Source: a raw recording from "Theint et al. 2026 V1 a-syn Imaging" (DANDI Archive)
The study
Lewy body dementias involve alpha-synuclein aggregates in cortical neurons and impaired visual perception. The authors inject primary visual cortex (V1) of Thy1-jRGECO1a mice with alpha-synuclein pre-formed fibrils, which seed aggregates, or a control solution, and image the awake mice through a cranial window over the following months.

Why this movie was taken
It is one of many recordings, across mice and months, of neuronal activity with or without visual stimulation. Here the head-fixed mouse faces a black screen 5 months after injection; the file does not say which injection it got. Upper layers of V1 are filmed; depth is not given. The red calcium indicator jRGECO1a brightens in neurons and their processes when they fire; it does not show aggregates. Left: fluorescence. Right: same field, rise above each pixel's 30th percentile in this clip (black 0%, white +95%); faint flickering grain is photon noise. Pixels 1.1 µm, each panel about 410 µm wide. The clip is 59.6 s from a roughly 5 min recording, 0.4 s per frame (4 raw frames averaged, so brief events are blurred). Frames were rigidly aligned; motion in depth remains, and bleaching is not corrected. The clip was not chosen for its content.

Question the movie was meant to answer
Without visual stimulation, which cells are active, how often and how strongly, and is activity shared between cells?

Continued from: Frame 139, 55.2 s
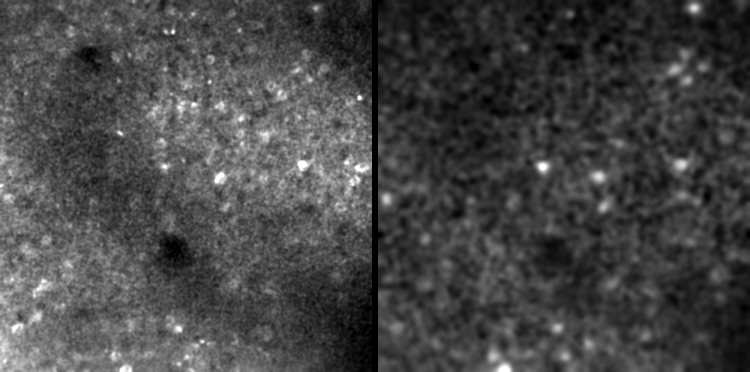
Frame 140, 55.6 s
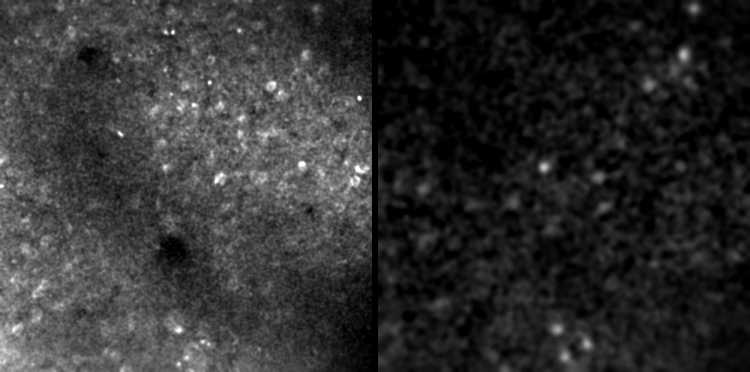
The widespread rise collapses within 0.4 s to a few scattered neurons, so it did not become sustained population activity. Neuropil falls from about 18% to 4% above baseline as cell outlines return to normal, which supports the suspicion that a depth shift supplied part of the broad lift at 55.2 s; brief activity that ended with the movement would look similar.

The cell bordering the dim band stays clearly raised but below its peak, as expected if its spiking has slowed and the calcium is being cleared; now that focus is normal, this is the best evidence of real firing. The cell about 65 µm away falls to about half and looks more ring-like again, by decay, refocusing or both. The repeat burster and the strong lower-side edge soma fall to about a third or less. That rate is normal for this sensor after a short burst, so their earlier signals may have been real spiking that stopped; the frames cannot separate this from focus.

In the far-corner cluster one soma brightens while others fade, and another rises about 50 µm away. Three lower-side somata also stay or become modestly raised. Some are probably firing, though refocusing may reveal others.

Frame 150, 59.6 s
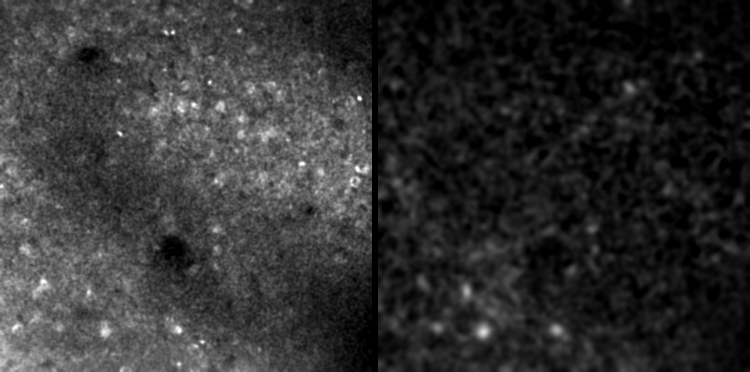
V1 ends the clip as it began, with sparse activity moving between small subsets of cells. A soma near the large vessel gap is raised at 56.4 s, with a modest neuropil lift, and others stay up from 56.4 to 56.8 s. At 57.6 s the probable repeat burster fires moderately with a cell about 55 µm away, and both are quiet by 58.4 s, when almost the whole field is near baseline. A cell beside the gap follows at 58.8 s, and a lower-side soma fires strongly at 59.2 s.

By 59.6 s three other lower-side somata lead, amid a diffuse neuropil lift of about 10% on that side and much less across the band. Local shared input could drive both; outlines change only slightly, so depth motion is a minor concern. One of the three stayed raised from 55.2 to 57.2 s, probably a recurring active cell.

Overall, the clip supports sparse firing with a few stronger repeat bursters. Sharing is brief, but the same distant cells, the repeat burster, lower-side somata and a cell bordering the band, took part together at 16.0-16.4, 23.2-24.0 and 41.2-42.0 s in varying combinations. That is better explained by a loose recurring ensemble than by motion, although motion blurs its edges.

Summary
In upper-layer V1, jRGECO1a converts spike-driven calcium entry into brightening, mainly in pyramidal neurons. The sensor decays quickly in these mice (half-decay 110-180 ms in V1 under anaesthesia, PMC6181368), so signals lasting a second or more mean continued firing, and loss within 0.4 s is normal once spikes stop. With no patterned image, firing probably reflects recurrent input and behavioural state. Activity was sparse and moved between small subsets of cells, separated by lulls (22.8, 31.6 and 54.8 s). One neuron at or beside a steadily bright spot was probably a repeat burster, strong at 3.6, 6.8-9.2, 16.0-16.8, 23.2-24.0, 40.0-42.4 and 44.0-46.0 s and more moderate later; most other cells gave brief transients. Three bouts of near-coincident firing, at 16.0-16.4, 23.2-24.0 and 41.2-42.0 s, involved overlapping sets of distant cells, and none recruited a lasting ensemble. Broad neuropil lifts of 15-18% at 23.2 and 55.2 s, and of 7-10% at 40.8-41.6 s, came with changed cell outlines, so depth motion added to them; the lift at 16.0 s did not clearly do so. Field-wide dips of about 12-15% (6.0, 38.8-39.6, 43.6-44.0 s) left outlines largely intact, which fits reduced neuropil activity better than a depth shift, but does not prove silence.

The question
The movie answers this partly. Which cells are active is fairly clear for the strongest: the probable repeat burster, several lower-side somata and a cell bordering the dim band. The burster had about six strong bouts in a minute and reached the +95% display limit in at least four, so its peak is unknown. Most other cells rose briefly and less often; 0.4 s averaging and defocus prevent a reliable event count. Sharing is brief but probably real for some cells. Of 92 sources that rose above threshold, 10 were up at 23.6 s and 12 at 55.2 s, where randomly time-shifted traces exceeded 9 in no more than about 1% of trials. Eight of the 12 active at 41.2-42.0 s had also been active at 23.2-24.0 s. Five of these cells were correlated pair by pair above time-shifted controls, though they were picked after seeing the bouts. Focus was abnormal in parts of 23.2-23.6 and 41.2-41.6 s, and at 55.2 s, but close to normal at 16.0, 24.0 and 42.0 s, when leading members were still bright. Spike rates and any fibril effect cannot be judged here.

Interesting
1. The probable repeat burster often fires largely alone (8.0, 40.4 s), even when neuropil is low (44.0 s), yet also joins the shared bouts. It could be unusually excitable, strongly driven or high in sensor. Repeated activity: fairly sure; single-cell identity: moderately sure, since a neighbour about 15 µm away fires separately at 29.6 s. Targeted patch recording with calcium imaging, plus z-stacks, would test both.

2. The same cells return together: the burster, the isolated and pair cells of the lower side (16.0, 23.6 and 41.6 s), and another lower-side soma and the border cell (23.6 and 41.6 s). This looks like a loose ensemble, as described for spontaneous activity in mouse visual cortex (PMC8376248). Moderate confidence. The full recording, with motion-matched frames and shuffled-time correlations, would test it.

3. Neuropil and somata can separate: neuropil lifts at 46.4 s with little strong somatic firing and normal outlines, and falls across the field at 6.0 and 38.8 s. Lifts often coincide with tissue motion, so the animal's own movement may drive both. Low to moderate confidence. A static red fluorophore, an axonal or glutamate sensor, and running and pupil records would help distinguish activity from motion.

